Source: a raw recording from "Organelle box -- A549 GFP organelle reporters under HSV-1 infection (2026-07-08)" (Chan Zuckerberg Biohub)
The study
Live A549 human lung adenocarcinoma cells, each well carrying one GFP organelle marker (SEC61B, TOMM20, TOMM70, PEX3 or ATP1B3), are filmed uninfected or after adding mCherry-tagged herpes simplex virus 1 at MOI 3.

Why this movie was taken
It is one field of a collection made to follow organelles with and without infection; nobody chose it for what it shows, and it may be uneventful. This is an infected well. With this marker there are 32 infected fields (wells B1, C1) and 18 uninfected fields (A1, D1); fields of one well may overlap and are not independent replicates. Top left: GFP-SEC61B, endoplasmic reticulum marker, maximum projection that may not span the cells' whole depth. Top right: label-free phase, one plane. Bottom left: viral mCherry, which reports infected cells and fills them, one plane. Bottom right: Hoechst (DNA), one plane. Spinning-disk confocal, 0.351 µm per pixel. Seven frames at 0, 3, 6, 9, 12, 15 and 18 h after virus addition; cells can move, divide or detach unseen between frames. Fluorescence is reduced in size, with fixed contrast and gamma 0.7; the brightest parts can saturate. No correction for bleaching, drift or focus.

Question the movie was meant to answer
Do the ER marker, cell shape, DNA stain and viral mCherry signal change over 18 h after virus addition, and if so when and in which cells?

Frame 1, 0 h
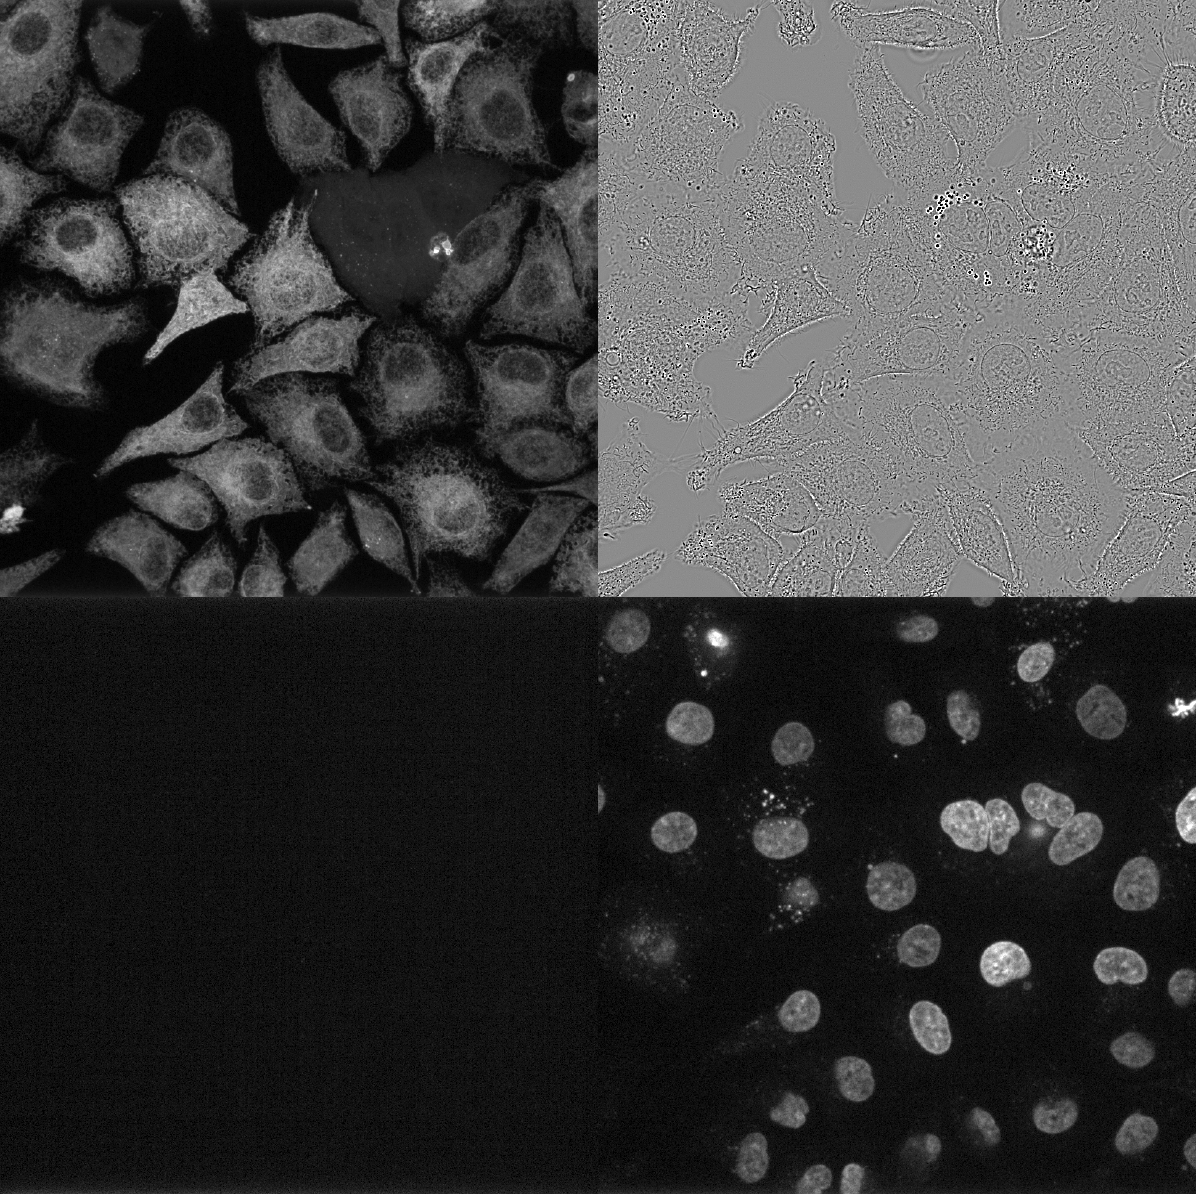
These A549 lung adenocarcinoma cells carry GFP on SEC61B, a subunit of the ER channel that threads new proteins into or across the membrane. The ER is continuous with the nuclear envelope, so the marker shows both the protein-making network and the membrane enclosing the DNA. From other work, HSV-1 delivers its genome to the nucleus, makes its glycoproteins at the ER and sends new capsids out through the nuclear envelope. The experiment asks whether, and in which cells, this disturbs the ER, nucleus and cell shape, with viral mCherry reporting infected cells.

At 0 h no cell shows mCherry above background, as expected before viral gene expression; this does not tell us which cells have taken up virus. Most cells are spread and attached, with dense ER around the nucleus thinning to a lacy periphery, and faint nuclear rims in some. Nuclei are mostly smooth ovals with textured chromatin. The population is already uneven: a patch of tightly apposed cells, probably three, has very little SEC61B, probably weak reporter expression. Several cells contain dark granules or Hoechst-positive cytoplasmic specks. A rounded cell at the field's edge has ragged, condensed chromatin and is probably in mitosis, while a few compact, very bright Hoechst bodies elsewhere are probably dying cells or remnants. These features precede any visible infection, so they cannot later be credited to it.

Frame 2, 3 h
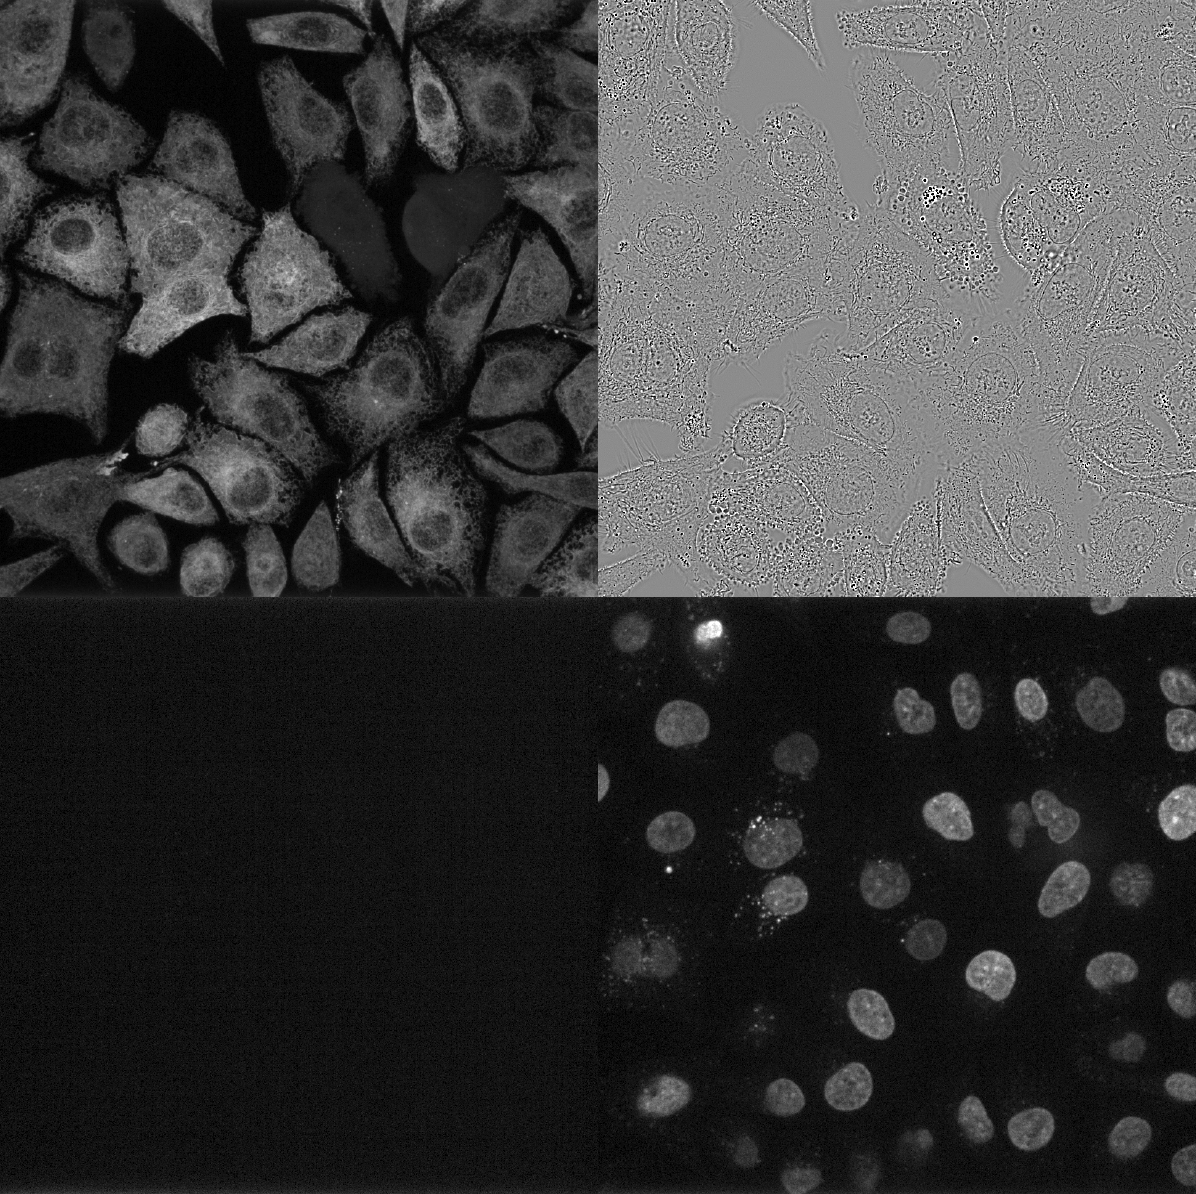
Infection is still silent at 3 h: no cell shows mCherry above background, and most keep perinuclear ER, a lacy periphery and textured, oval nuclei. From other work, HSV-1 can already be in the nucleus expressing early genes by now, so a delay in making and maturing enough mCherry is as plausible as absence of virus.

The cells are instead crawling, spreading and dividing, and together cover slightly more of the substrate than at 0 h (about 80% against 76%). The rounded cell with ragged chromatin at the field's edge has most likely completed mitosis: two paired nuclei now lie there. The SEC61B-poor patch has come apart, one cell crawling away from the other two, which stay pressed together.

A spindle-shaped cell has probably retracted into a compact round one, its nucleus lifted out of the Hoechst plane. Without mCherry, mitotic entry, loss of adhesion and early infection all remain possible.

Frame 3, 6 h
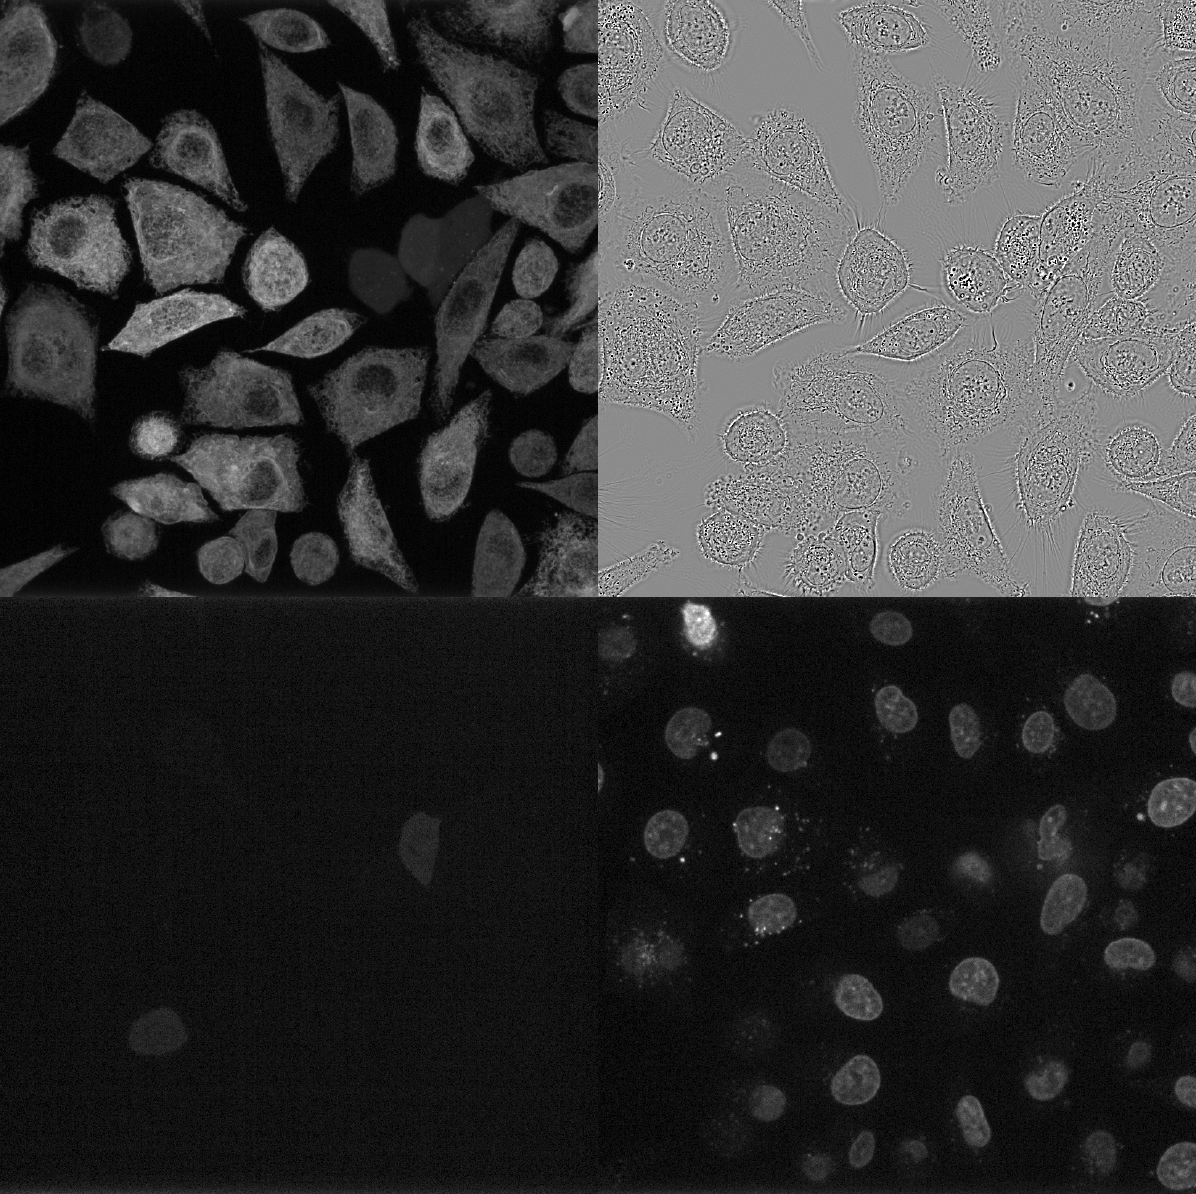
Viral expression has become visible by 6 h, with weak mCherry in just two cells and a trace at the edge of detection in a third. One of the two is the compact round cell in the lower left, already rounded at 3 h, so there the shape change came before the detectable reporter. The other is the middle SEC61B-poor cell; its mCherry stops at a sharp border with the equally poor cell pressed against it. The third is still spread with lacy ER, so full rounding is not a precondition for expression.

Across the field, mCherry-negative cells are also pulling in. Broad cells shrink into spindles or spheres, retraction fibres mark former attachments, and gaps open between neighbours; the area covered by cells falls from about 80% to 61%. Their ER loses much of its lacy fringe and packs over the nucleus, which may be simple compaction with no loss of ER. Some rounded cells' nuclei look dim, probably lifted out of the Hoechst plane.

Two uninfected fields filmed on the same schedule do not contract over these hours; their covered area rises slightly. Infected fields from this well and another contract alike. Imaging stress is therefore unlikely, and infection still below mCherry detection, or the virus inoculum itself, is the better explanation.

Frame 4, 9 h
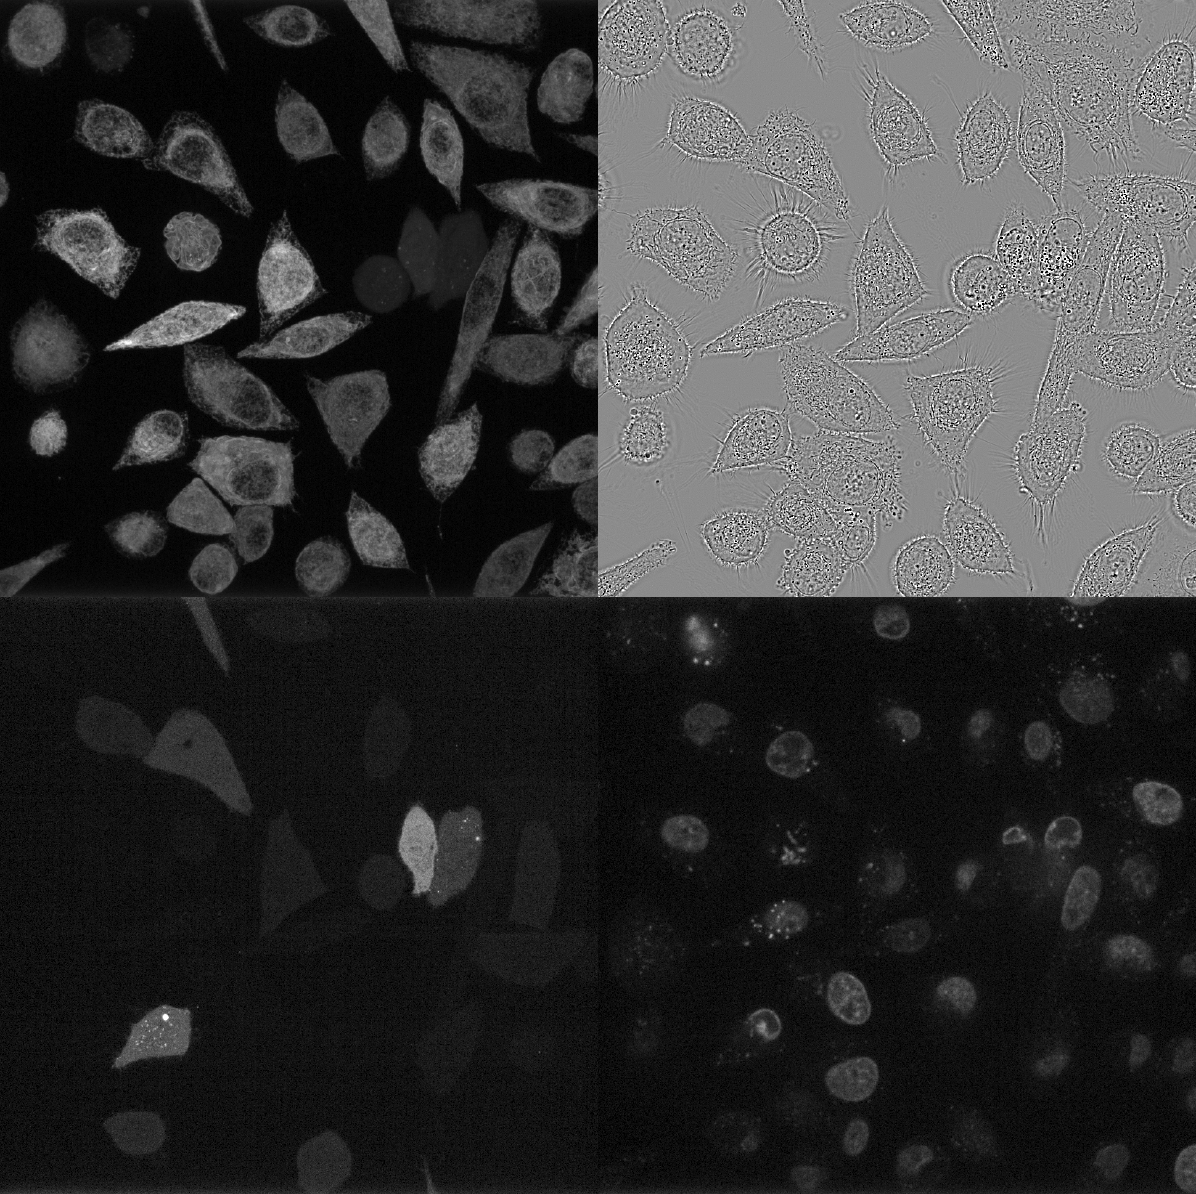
Viral gene expression is now spreading across the population but out of step: mCherry is visible in over a dozen cells, from barely detectable to strong. Such spread is expected, since onset in HSV-1-infected cells commonly varies by more than 3 h [PMC5671993]. The two first positives are brighter. The other two SEC61B-poor cells have joined the middle one, but one is about a third as bright and the other less than a tenth, so low reporter alone does not set the pace. In the teardrop-shaped early positive and the two brighter SEC61B-poor cells, Hoechst is concentrated at the nuclear rim around a paler interior, one with a bright internal clump. HSV-1 replication compartments are known to push host chromatin to the periphery as they grow [PMC6832731], so this probably marks advanced infection, although early apoptosis also marginates chromatin.

The lower-left positive cell appears to have re-spread from a sphere into a teardrop, so its rounding was reversible. Elsewhere cells keep retracting, including some without clear mCherry, leaving long fibres. Their ER is compacted but persists, with no evident SEC61B loss tied to mCherry.

One broad cell has rounded up, with rod-like Hoechst clumps, sheet-like ER and a trace of mCherry: probably mitosis, though its earlier Hoechst specks make this uncertain.

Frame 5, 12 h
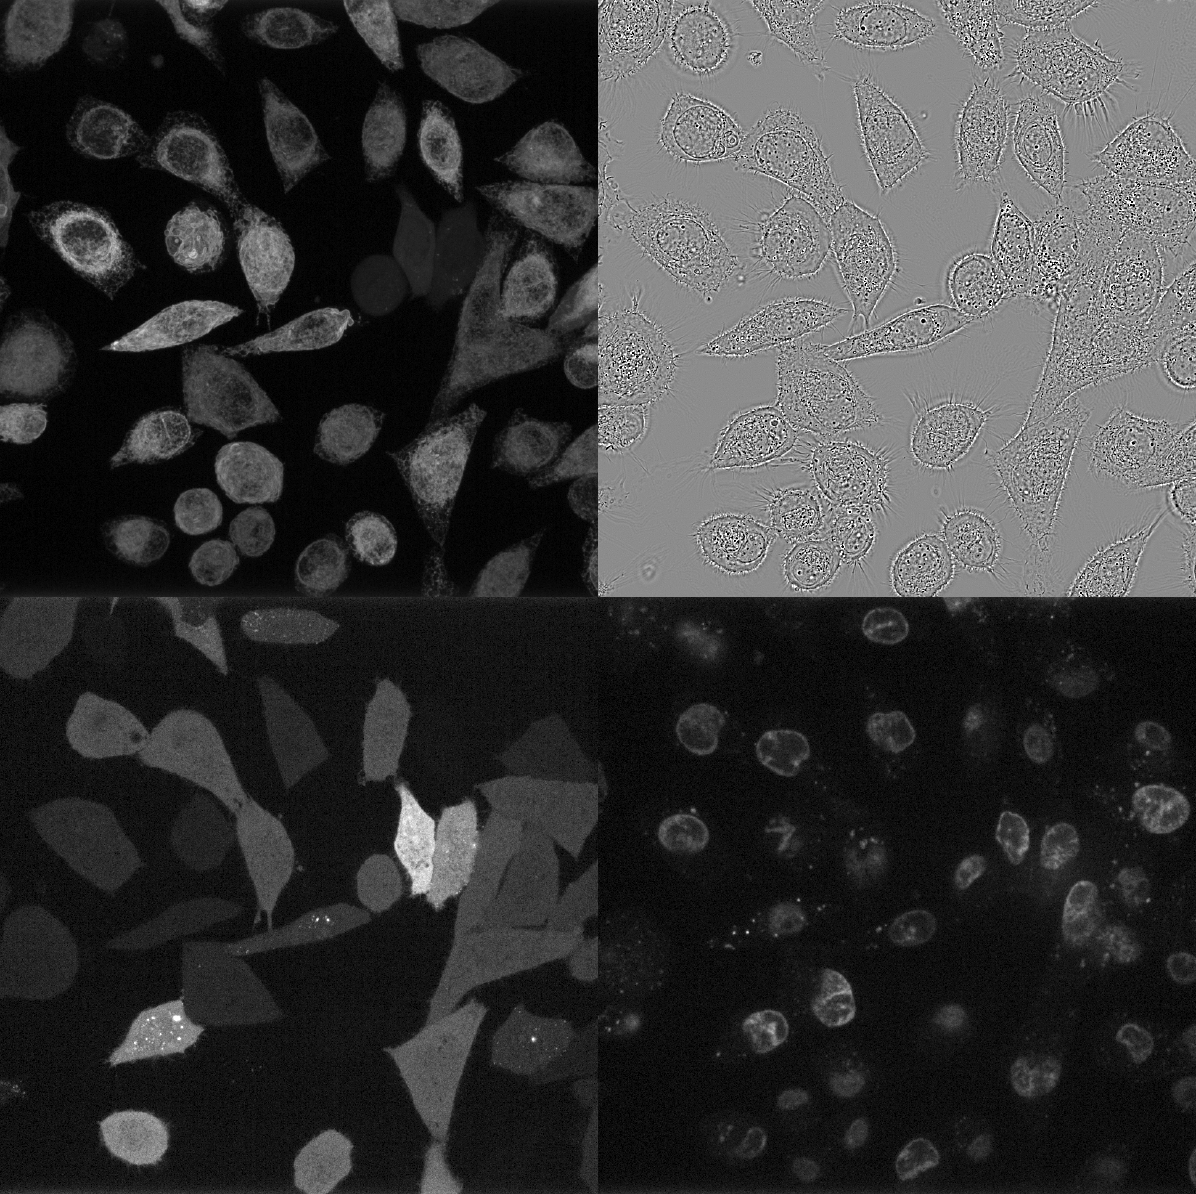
Viral gene expression now involves most cells but remains out of step. Most mCherry-positive cells have brightened and many former negatives have joined, a few with bright puncta of unknown nature. Chromatin is being pushed aside in many more nuclei, leaving Hoechst rims and bars around pale spaces, a pattern almost absent from uninfected nuclei at this hour. One weakly positive cell below centre has a nucleus split by such a bar, so remodelling does not need strong mCherry. Its spread through intact nuclei favours viral replication compartments over apoptosis. In the lower-left early positive cell, SEC61B lines cross the nucleus, probably an infolded nuclear envelope.

A spindle and an oval neighbour, distinct at 9 h and unequal in mCherry, now carry the same level across a nearly lost border. They may be fusing, as HSV-1 fusion glycoproteins allow, or overlapping closely.

Rounding does not track the reporter: several cells in the lower cluster have rounded without clear mCherry, while compact cells to their right have re-spread as mCherry rose. Uninfected fields show no such general rounding, so an early, partly reversible phase of infection fits better than handling or imaging stress.

The presumed mitotic cell remains undivided with clumped Hoechst and brighter mCherry. Cells making viral ICP0 before mitosis are known to stall early in it [PMC3447814], so mitotic arrest is possible.

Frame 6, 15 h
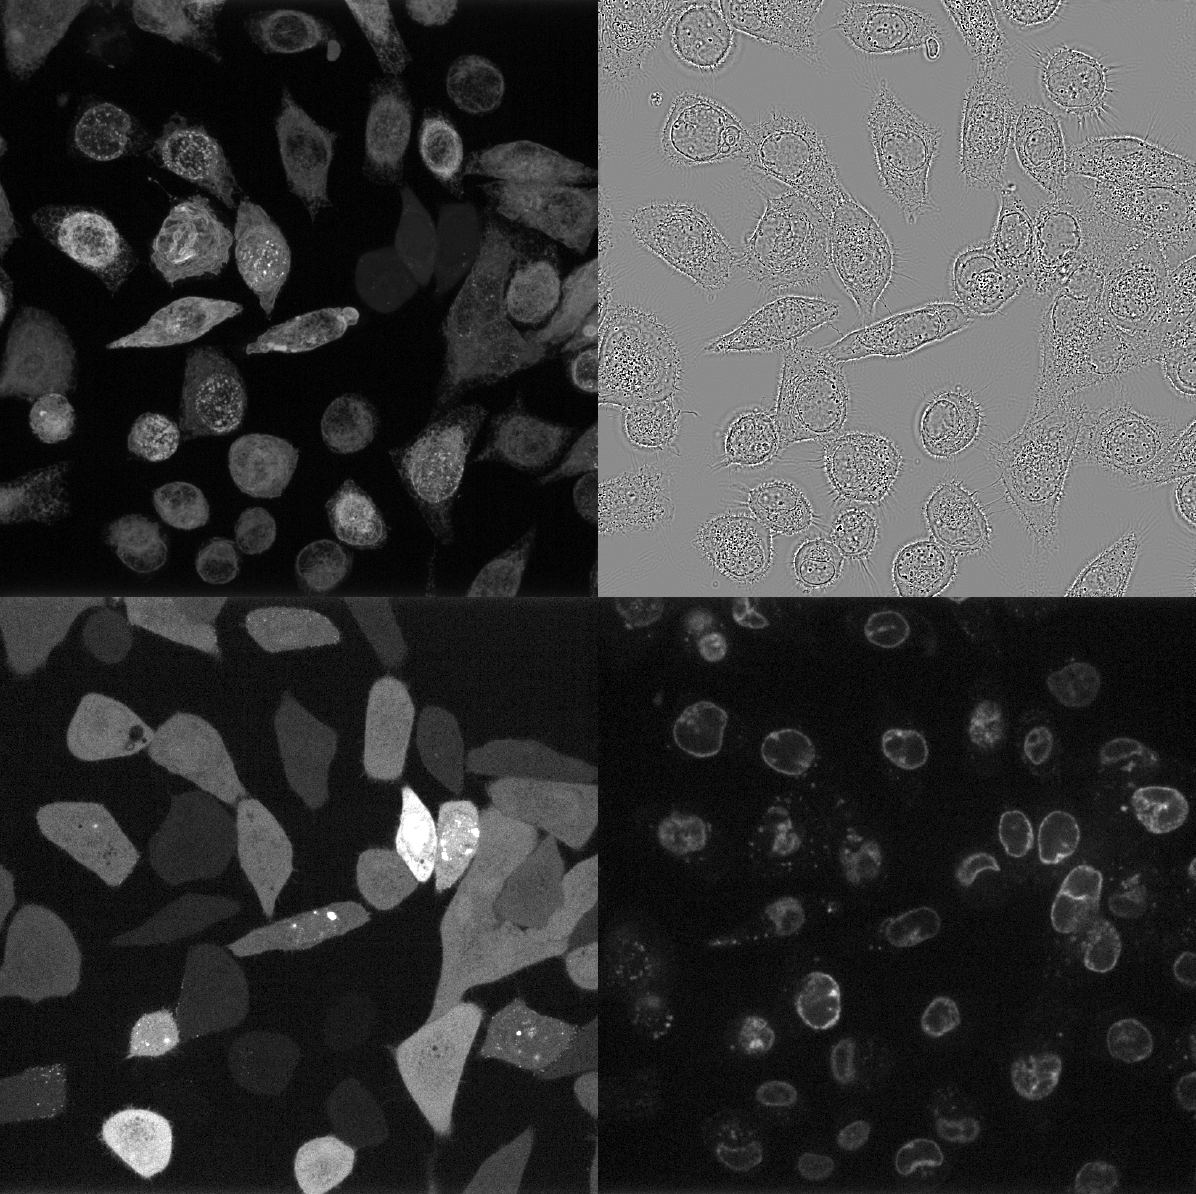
Infection has moved deeper into its late phase. mCherry rises in most positive cells, and three rounded cells in and near the lower cluster that were negative at 12 h now carry it faintly, while others beside them stay negative. A broad cell near the upper edge has meanwhile rounded without clear mCherry. This order, and the absence of general rounding in uninfected fields, favours rounding as an early response to infection.

Most nuclei now have thin Hoechst rims, crescents or bars around cleared interiors, fitting expanding replication compartments. One lower-cluster sphere has such a rim with no detectable mCherry, so the nucleus can report infection first. SEC61B is also changing: in several positive cells, some only weakly so, it gathers into bright specks over the nucleus, which uninfected cells do not show. This may be nuclear-envelope folding or ER reorganisation, perhaps linked to glycoprotein production and capsid exit; neither is shown.

The two merging neighbours have lost their border and share even mCherry around two nuclei, so fusion is likelier than overlap.

The early positive teardrop cell has contracted again, with coarse ER and a smaller, clumped nuclear profile; injury is possible, but rounding may simply have shifted the optical section. The presumed mitotic cell has re-spread without visible division, its Hoechst still clumped, so stable arrest now looks wrong; mitotic slippage or a non-mitotic nucleus is likelier.

